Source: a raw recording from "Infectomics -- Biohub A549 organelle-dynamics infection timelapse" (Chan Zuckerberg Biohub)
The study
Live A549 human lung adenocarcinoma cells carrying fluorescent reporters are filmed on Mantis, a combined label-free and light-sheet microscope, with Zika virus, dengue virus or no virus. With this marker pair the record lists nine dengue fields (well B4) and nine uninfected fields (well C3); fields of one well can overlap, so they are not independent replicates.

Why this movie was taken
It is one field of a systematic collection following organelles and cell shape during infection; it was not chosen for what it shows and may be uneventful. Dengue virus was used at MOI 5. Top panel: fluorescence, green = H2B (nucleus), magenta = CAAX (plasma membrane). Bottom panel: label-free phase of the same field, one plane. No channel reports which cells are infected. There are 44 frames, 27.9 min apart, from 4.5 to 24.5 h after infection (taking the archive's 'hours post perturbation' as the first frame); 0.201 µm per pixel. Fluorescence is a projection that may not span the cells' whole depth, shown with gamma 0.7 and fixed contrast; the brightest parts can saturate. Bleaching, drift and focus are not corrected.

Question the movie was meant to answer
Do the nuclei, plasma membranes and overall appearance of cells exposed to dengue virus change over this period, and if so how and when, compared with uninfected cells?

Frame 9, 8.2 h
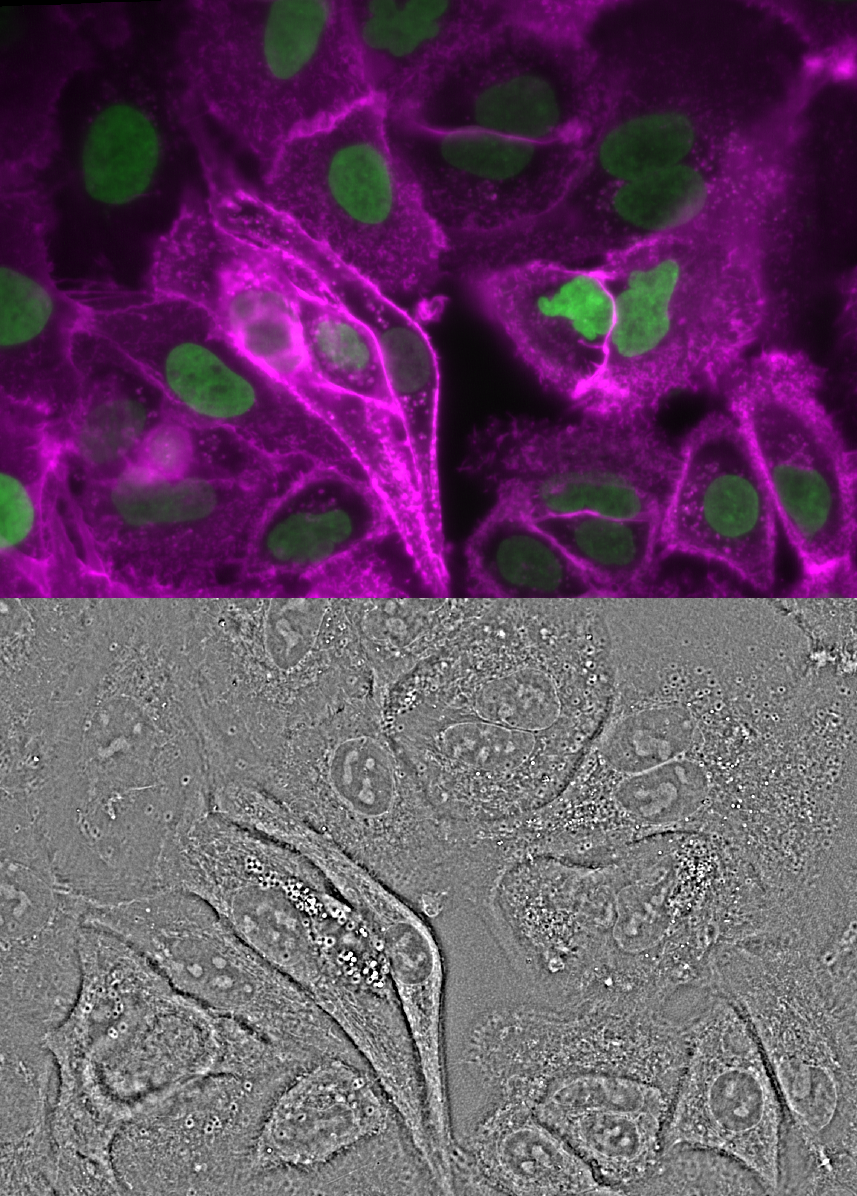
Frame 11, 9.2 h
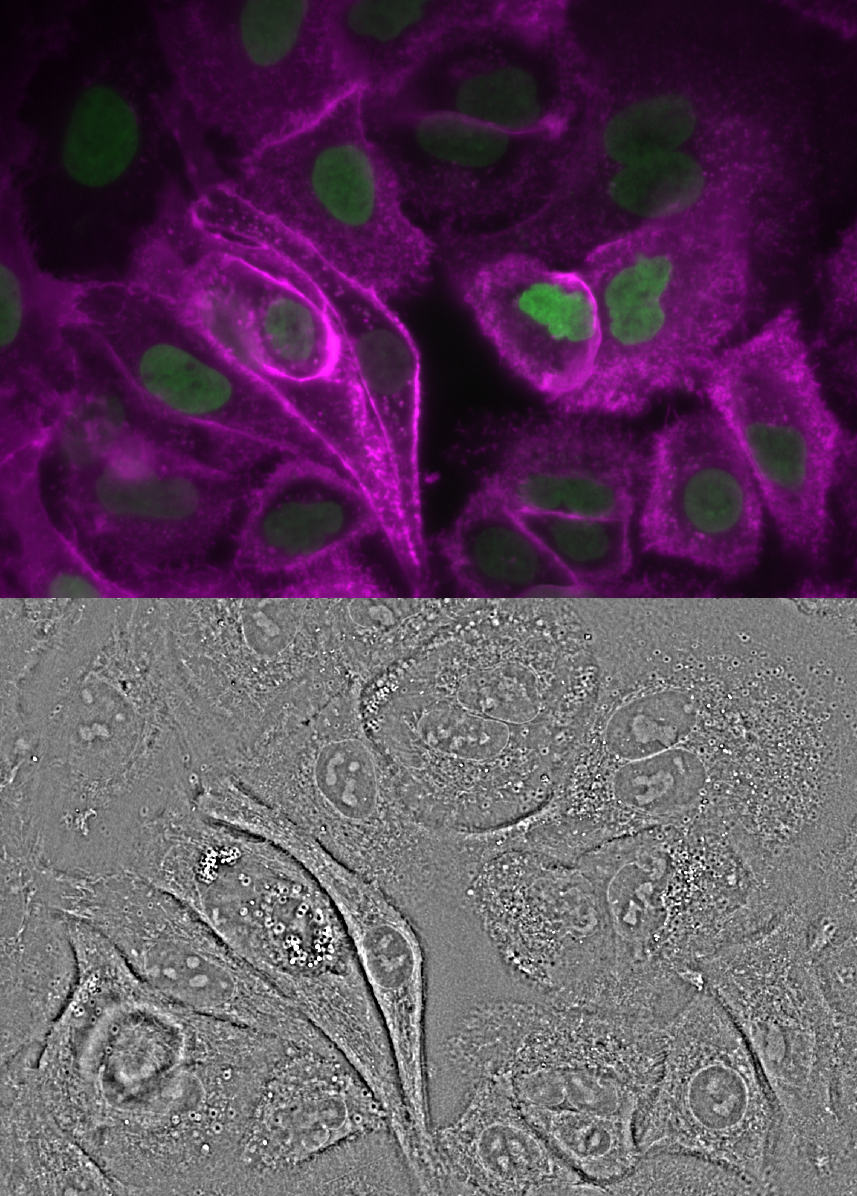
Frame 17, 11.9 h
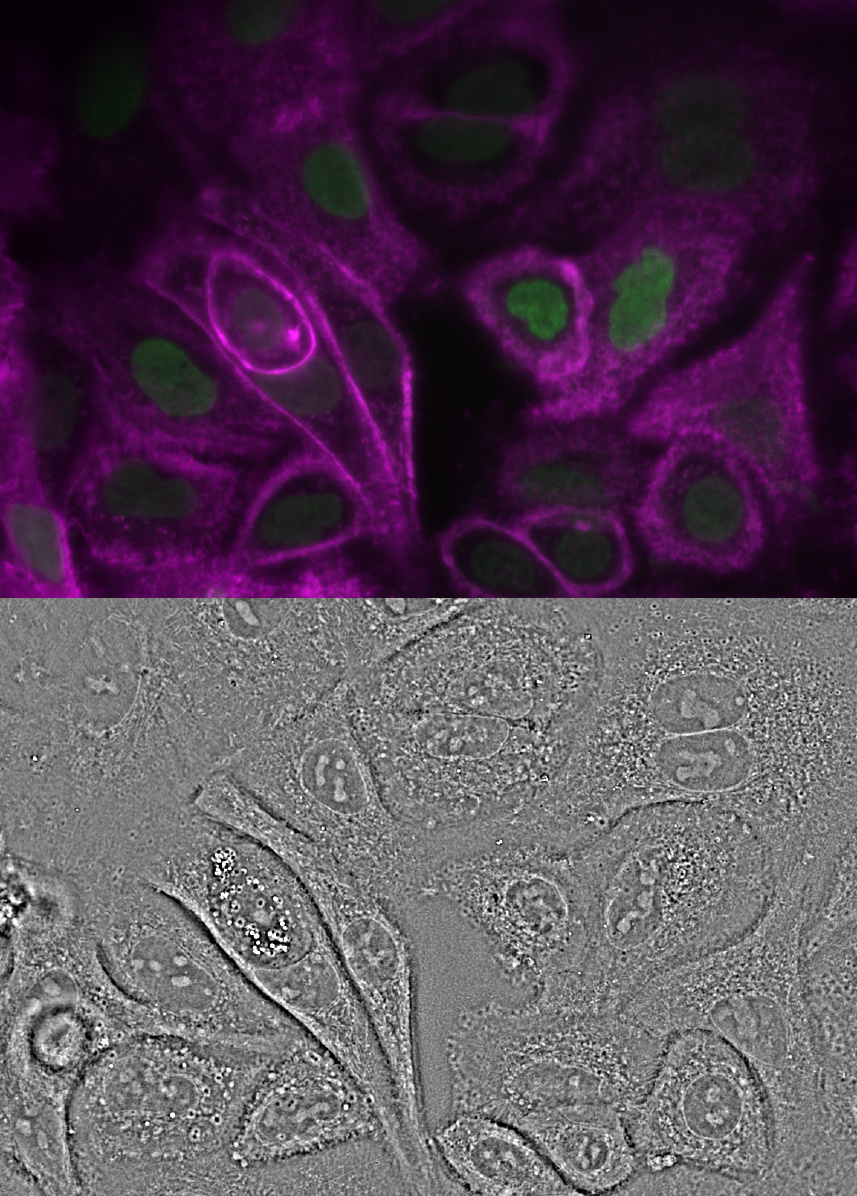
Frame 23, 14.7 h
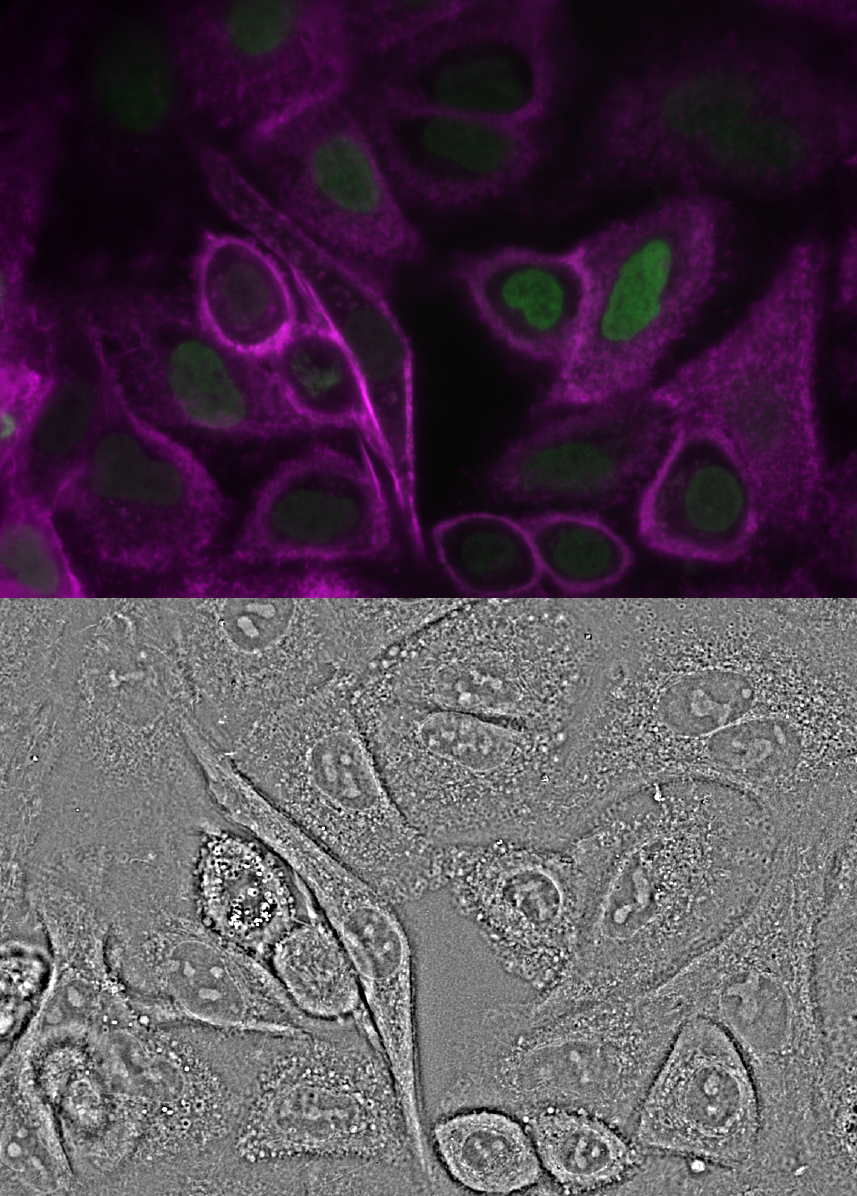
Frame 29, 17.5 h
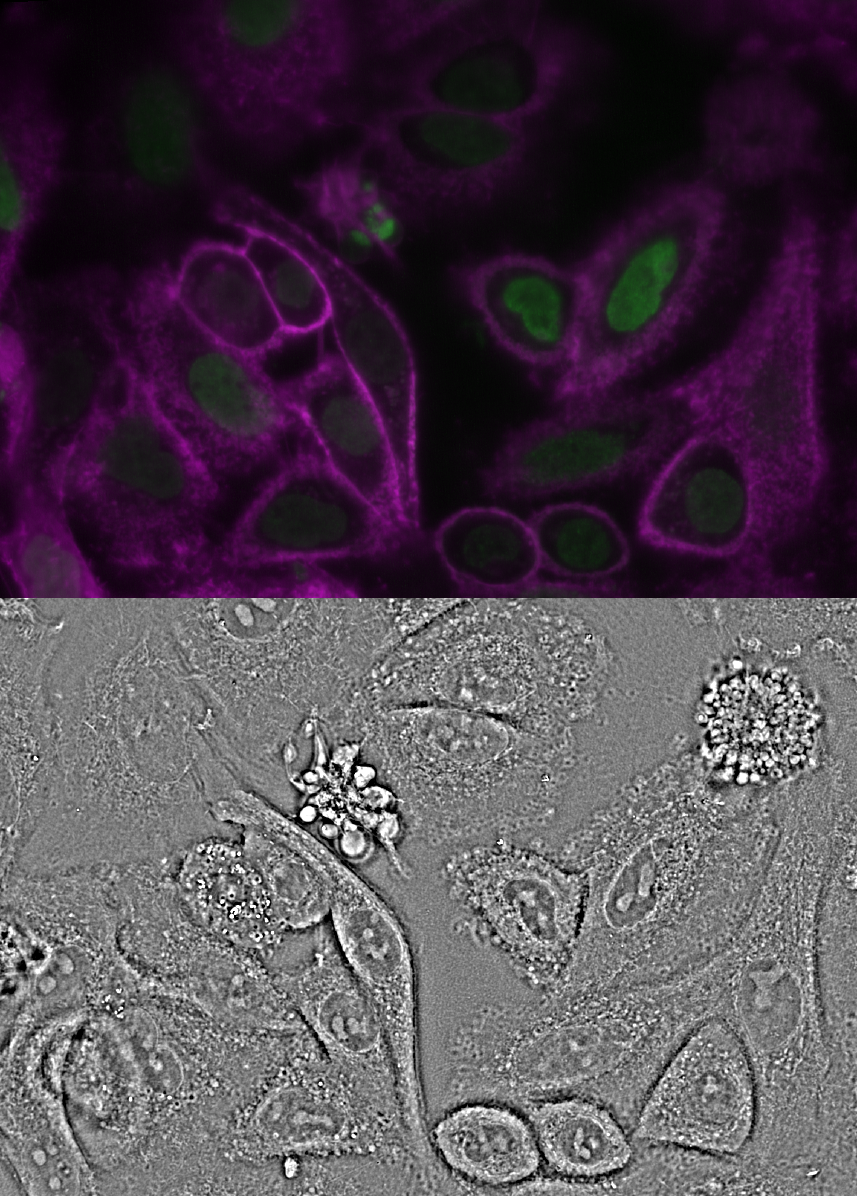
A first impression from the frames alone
A cell that looks engulfed by its neighbour ends up outside it when the neighbour rounds for mitosis. Seen: a CAAX-rich rim closes into a smooth oval around the granule-bearing cell (about 10.5-13.8 h), with the neighbour's nucleus pushed beside it. At 14.7 h the neighbour has rounded with clumped chromatin and the oval lies beside it. By 15.2 h there are two daughters, and the granule-bearing cell survives to the end. Established: some entotic cells are released alive in other lines [PMC10907354]. Inference: mitotic rounding of the outer cell may open the entotic vacuole or squeeze the inner cell out. Simple overlap of two cells in a projection explains it equally well.

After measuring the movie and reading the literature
A seemingly engulfed cell, uncovered when its neighbour divides
In one event, a lung cancer cell that looks enclosed by its neighbour for almost four hours lies outside it, alive, within the half hour in which that neighbour rounds up to divide; whether it was truly inside was not tested.

First, what could not be tested. Whether the cell was inside its neighbour needs the z-stack, which is not available here; the fluorescence is a projection, and projection of two overlapping cells could by itself give the picture of one inside the other. Whether division causes release needs many events; there is one.

In this dengue-exposed field, a spindle cell with bright granules lies beside its neighbour at 7.8-8.7 h. It rounds up, draws in a granule-filled tail and, in 9 of 9 frames from 10.5 to 14.3 h, appears as a smooth closed oval within the neighbour's outline.

Several things favour embedding. The neighbour's nucleus is swept round the oval, its bearing changing from -163° to 68° in four frames, and is flattened against it at 10.5 h (aspect 2.26, later 1.2-1.3). Oval and nucleus are both sharp in one phase plane, which the fluorescence projection cannot explain. The dark phase line of an edge facing medium covers 8-51% of the oval before release, then 84% and 93%.

Other measurements do not. CAAX haze lies over the host nucleus in frames 8-14, as overlap predicts. Phase-edge coverage later falls to 47-50%, within the earlier range, and granules affect it. Host membrane was not found in every direction outside the oval. The rim dims by half on release, but equally where a daughter still touches it. I put embedding at about 60% and a sealed enclosure at about 30%.

The end is clear as a sequence. At 14.3 h the neighbour is in prophase, still spread around the oval; at 14.7 h it is a rounded mitotic cell with the oval outside; at 15.2 h there are two daughters. The granule cell is intact at 24.5 h. The timing is seen; that rounding opened a pocket is inferred. Plain overlap followed by withdrawal would look the same.

No similar event was seen in 0 of 5 other fields, two uninfected, in a sparse visual search. Nothing links it to dengue.

The record has no paper. Live escape of inner cells is well known. The nearest paper, on A431 cells, takes its escape panel and its normal host-division panel from one video, and found no evident engulfment in A549. In mutant mouse cortex, inner cells are expelled during the outer cell's mitosis in about 19% of structures. What remains new is at most one possible A549 example with close timing. The observation is confirmed; its interpretation remains open.

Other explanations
1) Overlap: the granule cell rounds up above or below a flat neighbour and is uncovered when that neighbour rounds. About 35%. For: the fluorescence is a projection; haze over the host nucleus in frames 8-14; host membrane not found on all sides; same final frames expected. Against: nucleus displaced and flattened, no nucleus-oval crossing from about frame 15, both in one phase plane, weak phase edge before release. 
2) Deep pocket open on one side: about 30%, part of the 60% above and not separable from a sealed vacuole here; release would then be simple retraction. 
3) Embedded, but leaving anyway, with mitosis coincidental: about 40% of embedded cases, since n = 1. 
4) Dengue effect: not testable; no infection reporter, 1 event. Under 10%. 
5) Splice, drift or bleaching: under 2%.

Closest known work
PMC6076230 (opened, passages read): nearest. Live A431 movies show inner-cell escape, and host outcomes of normal division, aberrant division or death; the caption says the normal-division panel is from the same video as the escape panel. Differs: A431; the passages do not say that escape coincides with host rounding. It also reports engulfment not evident in A549. 
PMC9816111 (opened, passages read): mutant mouse cortex; inner cell expelled at any point of mitosis of the outer cell in about 19% of structures. Same: escape during host mitosis. Differs: tissue, mutant, often small inner cells. 
PMC5505699 (opened, passages read): the INNER cell's mitosis drives entosis; hosts more often multinucleate. 
PMC8885815 (opened, passages read): reversible entrapment lasting hours, with exit; not linked to host mitosis in the passages read. 
PMC10907354, PMC9102690 (opened, passages read): reviews; 12-18% of inner cells released alive; crescent-shaped host nucleus. 
What is left as new: at most one possible A549 example timed to a single 28-min interval. No dengue, Zika or infected-A549 cell-in-cell report was found.

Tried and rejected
CAAX rim brightness as a count of membranes: halves on release, but equally where a daughter still touches, and the spindle-edge reference was erratic. Distance to the next membrane outside the oval: noisy, with no peak in some directions, so it neither shows nor excludes a complete host cover. First phase-edge measure, both sides of the rim, contaminated by granules and replaced by an outward-only one, which granules near the rim may still affect. Contours at frames 13 and 25 were mis-traced and excluded; that at frame 24 is imperfect where a daughter abuts. Three ovals in other fields: two dengue ones look like rounded or shrinking cells, the uninfected one like a free-standing round cell; none clearly a cell-in-cell opening at division.

